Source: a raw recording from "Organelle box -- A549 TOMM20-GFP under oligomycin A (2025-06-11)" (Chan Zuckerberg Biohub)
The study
Live, uninfected A549 human lung adenocarcinoma cells, GFP-tagged at the endogenous TOMM20, were given oligomycin A (0.5 or 5 uM), which blocks mitochondrial ATP synthase, or DMSO vehicle. Filming began about 3 h or 21 h after treatment, with nine fields per condition.

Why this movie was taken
It is one vehicle-control field (well 01, DMSO only, no oligomycin), given DMSO 21 h before the first frame, for comparison with the oligomycin wells. It was not chosen for any event. Top left: TOMM20-GFP (mitochondrial outer membrane). Top right: brightfield, one plane. Bottom left: nuclear stain. Bottom right: merge, GFP green and nuclear stain magenta. Spinning-disk confocal, 0.349 µm per pixel. Only 3 frames, at 21, 22 and 23 h after treatment, so cells can move, divide or detach unseen between them. GFP is a maximum projection that may not span the whole cell depth. Fluorescence is reduced in size and shown at gamma 0.7 with fixed contrast; the brightest parts can saturate. Bleaching, drift and focus are uncorrected. Fields of a well may overlap and are not independent replicates.

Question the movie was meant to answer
In vehicle-treated cells, what do the mitochondria, nuclei and cell outlines look like, and do they change over these three hourly frames?

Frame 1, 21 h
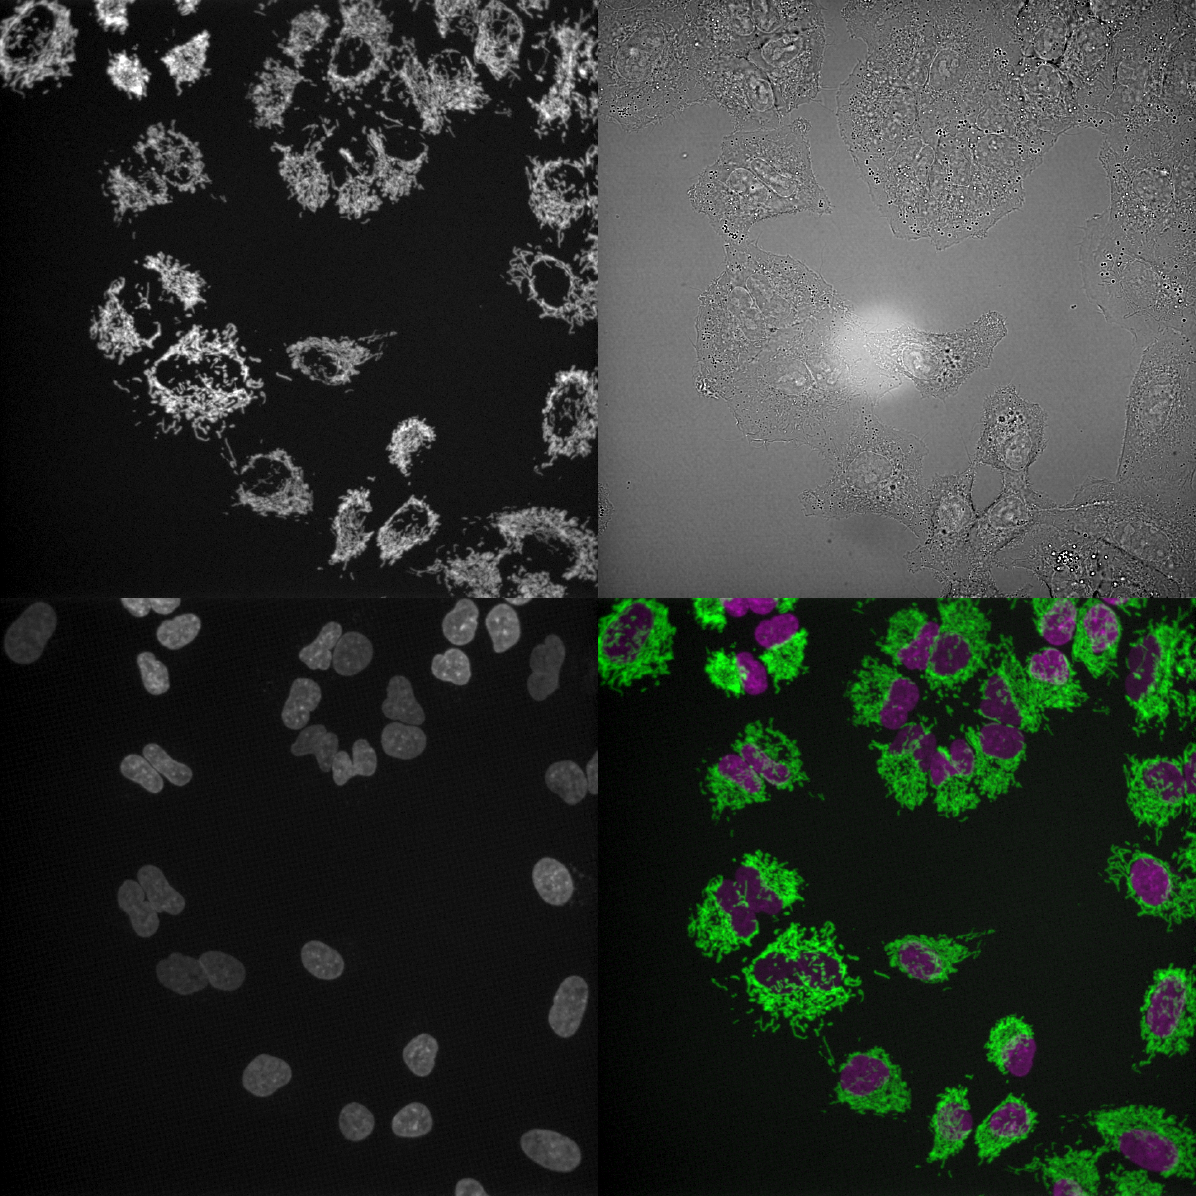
These A549 lung carcinoma cells carry GFP on TOMM20, an import receptor in the mitochondrial outer membrane, so the signal maps mitochondrial shape and position, not membrane potential or ATP output. Normally the respiratory chain pumps protons across the inner membrane and ATP synthase uses their return to make ATP, while fusion, fission and microtubule transport shape the network. Oligomycin blocks that synthase in sister wells; these cells received only DMSO, so they set the baseline.

At 21 h the cells look healthy and adherent. Their mitochondria form dense threads and short tubules around the nuclei, thinning toward flat margins that brightfield shows extending well beyond them. The network is not uniform: one large cell has thick, bright tubules encircling two touching nuclei, probably a binucleate cell, while a tapered neighbour sends mitochondria into a narrow extension. Near the top, about seven nuclei, some deeply lobed, form a ring within a broad, spread outline, with most mitochondria outside the ring and few at its centre. Partial cell borders run between several of these nuclei in brightfield, and their mitochondria fall into separate clusters, so this is more likely a tight colony than one multinucleate cell. Nuclei are smooth or lobed, with no obvious condensed mitotic chromosomes or apoptotic fragments. Dark granules in many cells may be lipid droplets or other vesicles.

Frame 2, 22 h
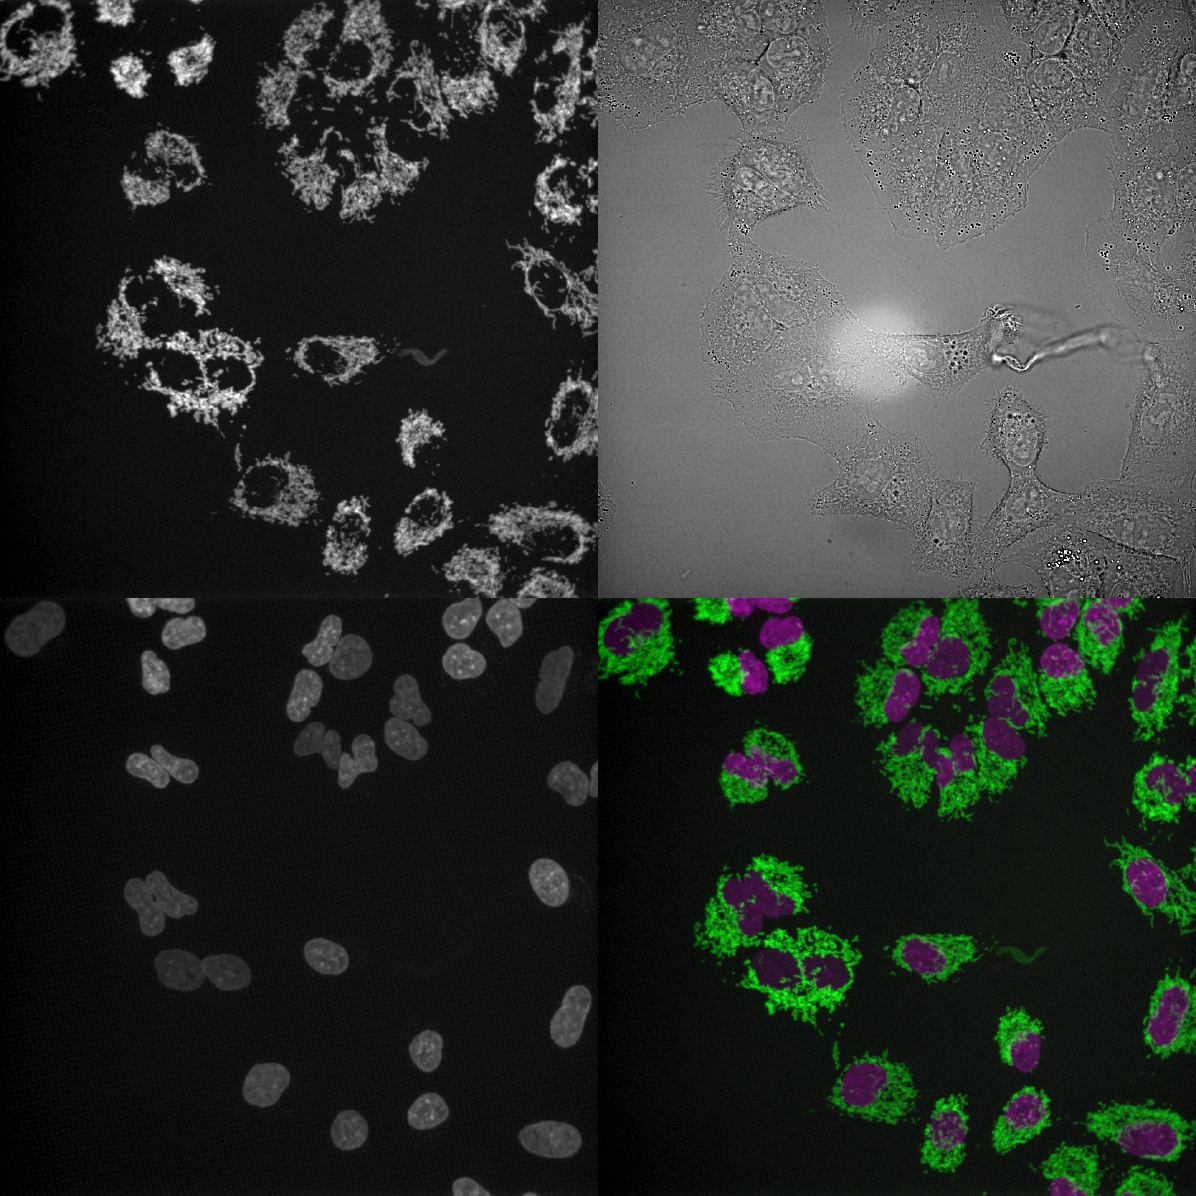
The cells pull in their margins, and their mitochondria draw in with them: the area the network covers falls by about an eighth. Next to the ring, two closely apposed cells, each with its own mitochondrial mass and separated by a line between their nuclei, have retracted together, leaving fine spikes that are probably retraction fibres. Two neighbours near the bottom have moved apart, their nuclei going from about 20 to 28 µm. The tapered cell has lost all but a few dots of mitochondria from its extension. The faint wavy signal beyond its tip coincides with a strand in brightfield that lies against the cell, so it is probably a fluorescent fibre rather than a mitochondrion.

In the bright, probably binucleate cell, mitochondria now run between the slightly separated nuclei, its outlying loops have been drawn in, and its tubules look thicker and more tightly packed. Altered transport or a different height of the cell could explain this. A few cells, such as the tapered one, have more broken tubules, but one at the right edge still extends long threads, and across the field tubule length has barely changed. So at this hour the network is mainly being gathered inward, with fragmentation confined to some cells. The ring of nuclei persists with its mitochondria still mostly outside. No cell is visibly in mitosis or dying.

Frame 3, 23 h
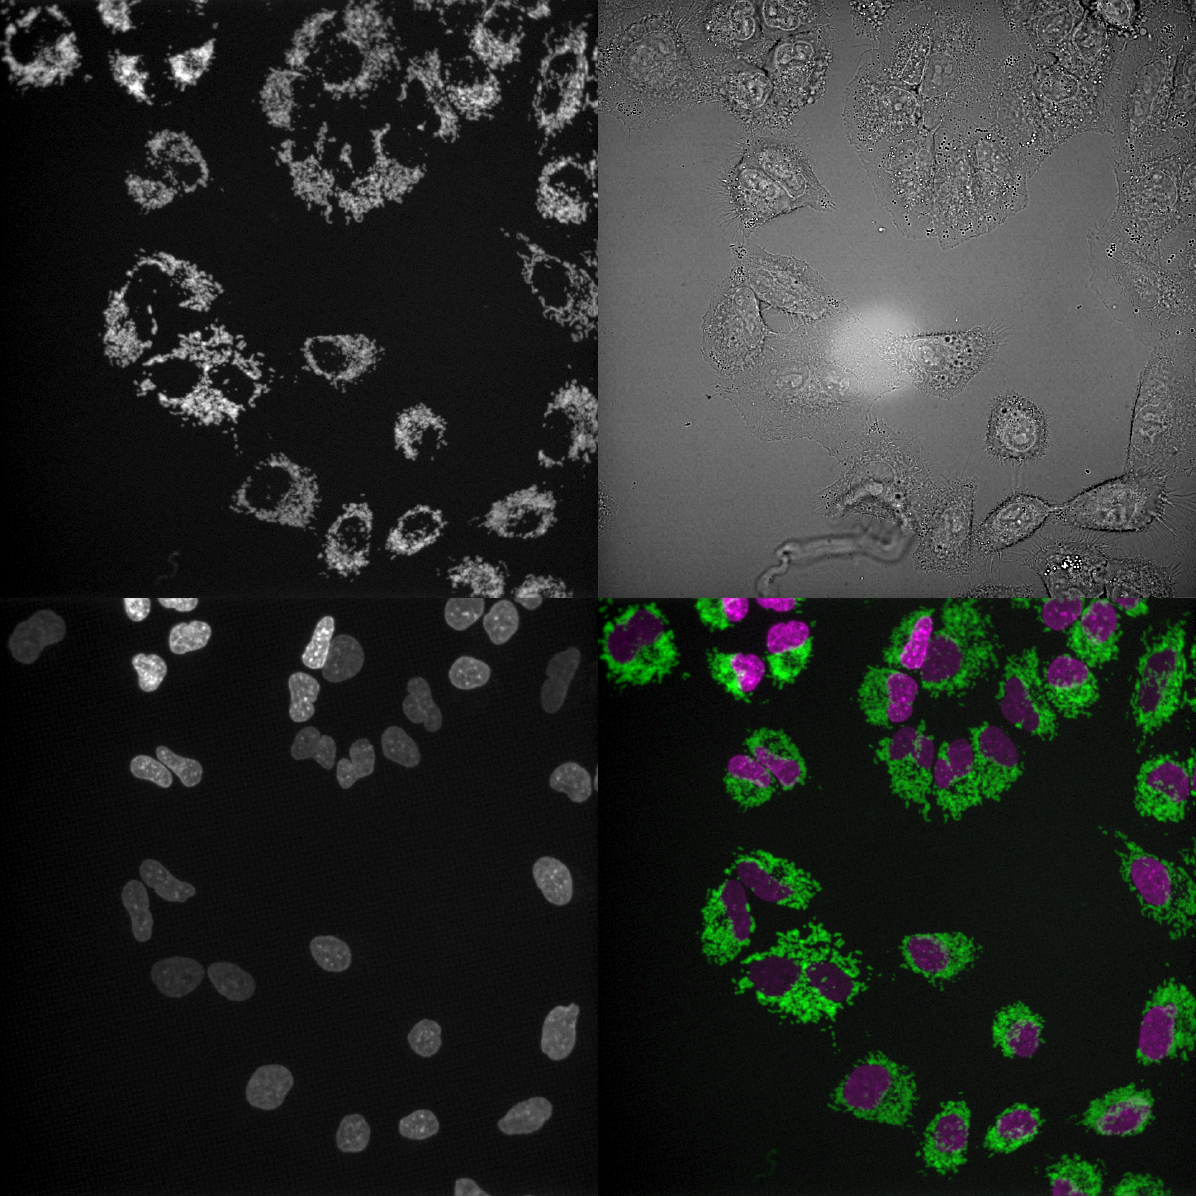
Many cells contract and pull apart over this hour, and their mitochondria become shorter. Near the bottom, one cell has detached from its lower neighbour and rounded up, while that neighbour keeps only a thin bridge to the spiky cell beside it, whose mitochondria have gathered closer to the nucleus. Just above the bright binucleate cell, two cells whose nuclei were touching have parted, and a gap crossed by fine fibres opens between them. The tapered cell has lost its extension. At the top edge a cell has contracted away from its neighbours and carries round blebs, a sign of strong cortical contraction or possibly early death.

Mitochondria across the field are now more broken into short rods and dots; the right-edge cell's long threads have split into shorter pieces. Fission outpacing fusion would explain this, perhaps through handling or light stress. Fine mitochondrial detail is as sharp as an hour earlier, so lost focus is unlikely to be the main reason. Because these cells received no oligomycin, the drug cannot be the cause.

Several nuclei, mainly in the clusters near the top, stain more brightly. In two of them the total dye signal has risen by more than half at almost unchanged area, so they have probably taken up or retained more dye rather than only compacted. The two parted cells' nuclei did not brighten, so the change does not simply follow contraction. No nucleus looks mitotic or fragmented.

A dark cleft now opens between cells in the ring's upper left, supporting a colony. The wavy signal moved with its drifting strand, confirming it is not mitochondrial.

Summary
Mitochondrial shape depends on fusion, fission and transport along the cytoskeleton, while adhesion and actomyosin contraction shape the cell around it. TOMM20-GFP shows where the outer membranes lie, but not whether ATP synthase is working. At 21 h these vehicle-treated A549 cells were mostly well spread, with threads and short tubules dense around interphase nuclei. By 22 h, several cells had drawn in their margins, leaving probable retraction fibres, and mitochondria were gathered inward; a few cells had more broken tubules, but tubule length across the field had barely changed. By 23 h, more cells had contracted and neighbours had separated. One lower cell rounded up without mitotic chromosomes, another kept only a thin bridge to a contracted, spiky neighbour, and a cell at the top edge contracted and blebbed. Mitochondria were now shorter rods and dots, probably because fission outpaced fusion; their detail stayed sharp, so lost focus is an unlikely cause. Some nuclei took on markedly more dye. No division or definite cell death was visible, though the blebbing cell may have been starting to die.

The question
The movie answers this partly. At 21 h, vehicle-treated cells have perinuclear mitochondrial networks, smooth or lobed interphase nuclei and mostly broad, flat outlines. All three features then change: margins retract (22 and 23 h), mitochondria gather inward (22 h) and shorten (mainly between 22 and 23 h), and some nuclei become brighter, clearest at 23 h. Three other fields of this well change in the same direction. One vehicle field from another well, first filmed only 3 h after DMSO, changes more, with widespread rounding by its third frame, so the change does not need a day in DMSO and probably comes with filming. The baseline is therefore not static, and fragmentation in oligomycin wells cannot be credited to the drug without time-matched controls. This movie cannot separate light, dye, handling or culture effects, nor measure respiration. Single fields with three hourly frames cannot show what happened between frames or how much wells vary.

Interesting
1. Contraction begins before most of the shortening: the network draws inward by 22 h, whereas free tubule ends become commoner mainly by 23 h, also in flat cells. A shared stress, perhaps light, may drive both; in retinal neuronal cells, hours of blue light shorten mitochondria in a DRP1-dependent way (PMC6277708). I am fairly sure of the shortening, unsure of its cause. Compare unimaged and lower-light wells using z-stacks, then inhibit DRP1 (fission) or ROCK (contraction).

2. Nuclei brighten unevenly: by 23 h one in the ring's upper left is narrower and far brighter than its neighbour. In two nuclei of the cluster beside the ring, total dye rose about 1.6- to 1.9-fold in the last hour with almost no change in area, which compaction alone would not give, while other nuclei, including those of two contracting cells, stayed the same. Dye entry may have risen or export fallen; some A549 cells exclude the DNA dye Hoechst and express more of the pump ABCG2 (PMC2234429), but the stain here is not named. Add a histone reporter, a membrane-integrity dye and an ABCG2 inhibitor.

3. The ring's nuclei, about seven with some lobed, face inward while mitochondria lie mostly outward in all frames. This could reflect colony polarity, a tentative idea because borders are incomplete. Stain membrane, E-cadherin, centrosomes and microtubules, and compare many colonies.

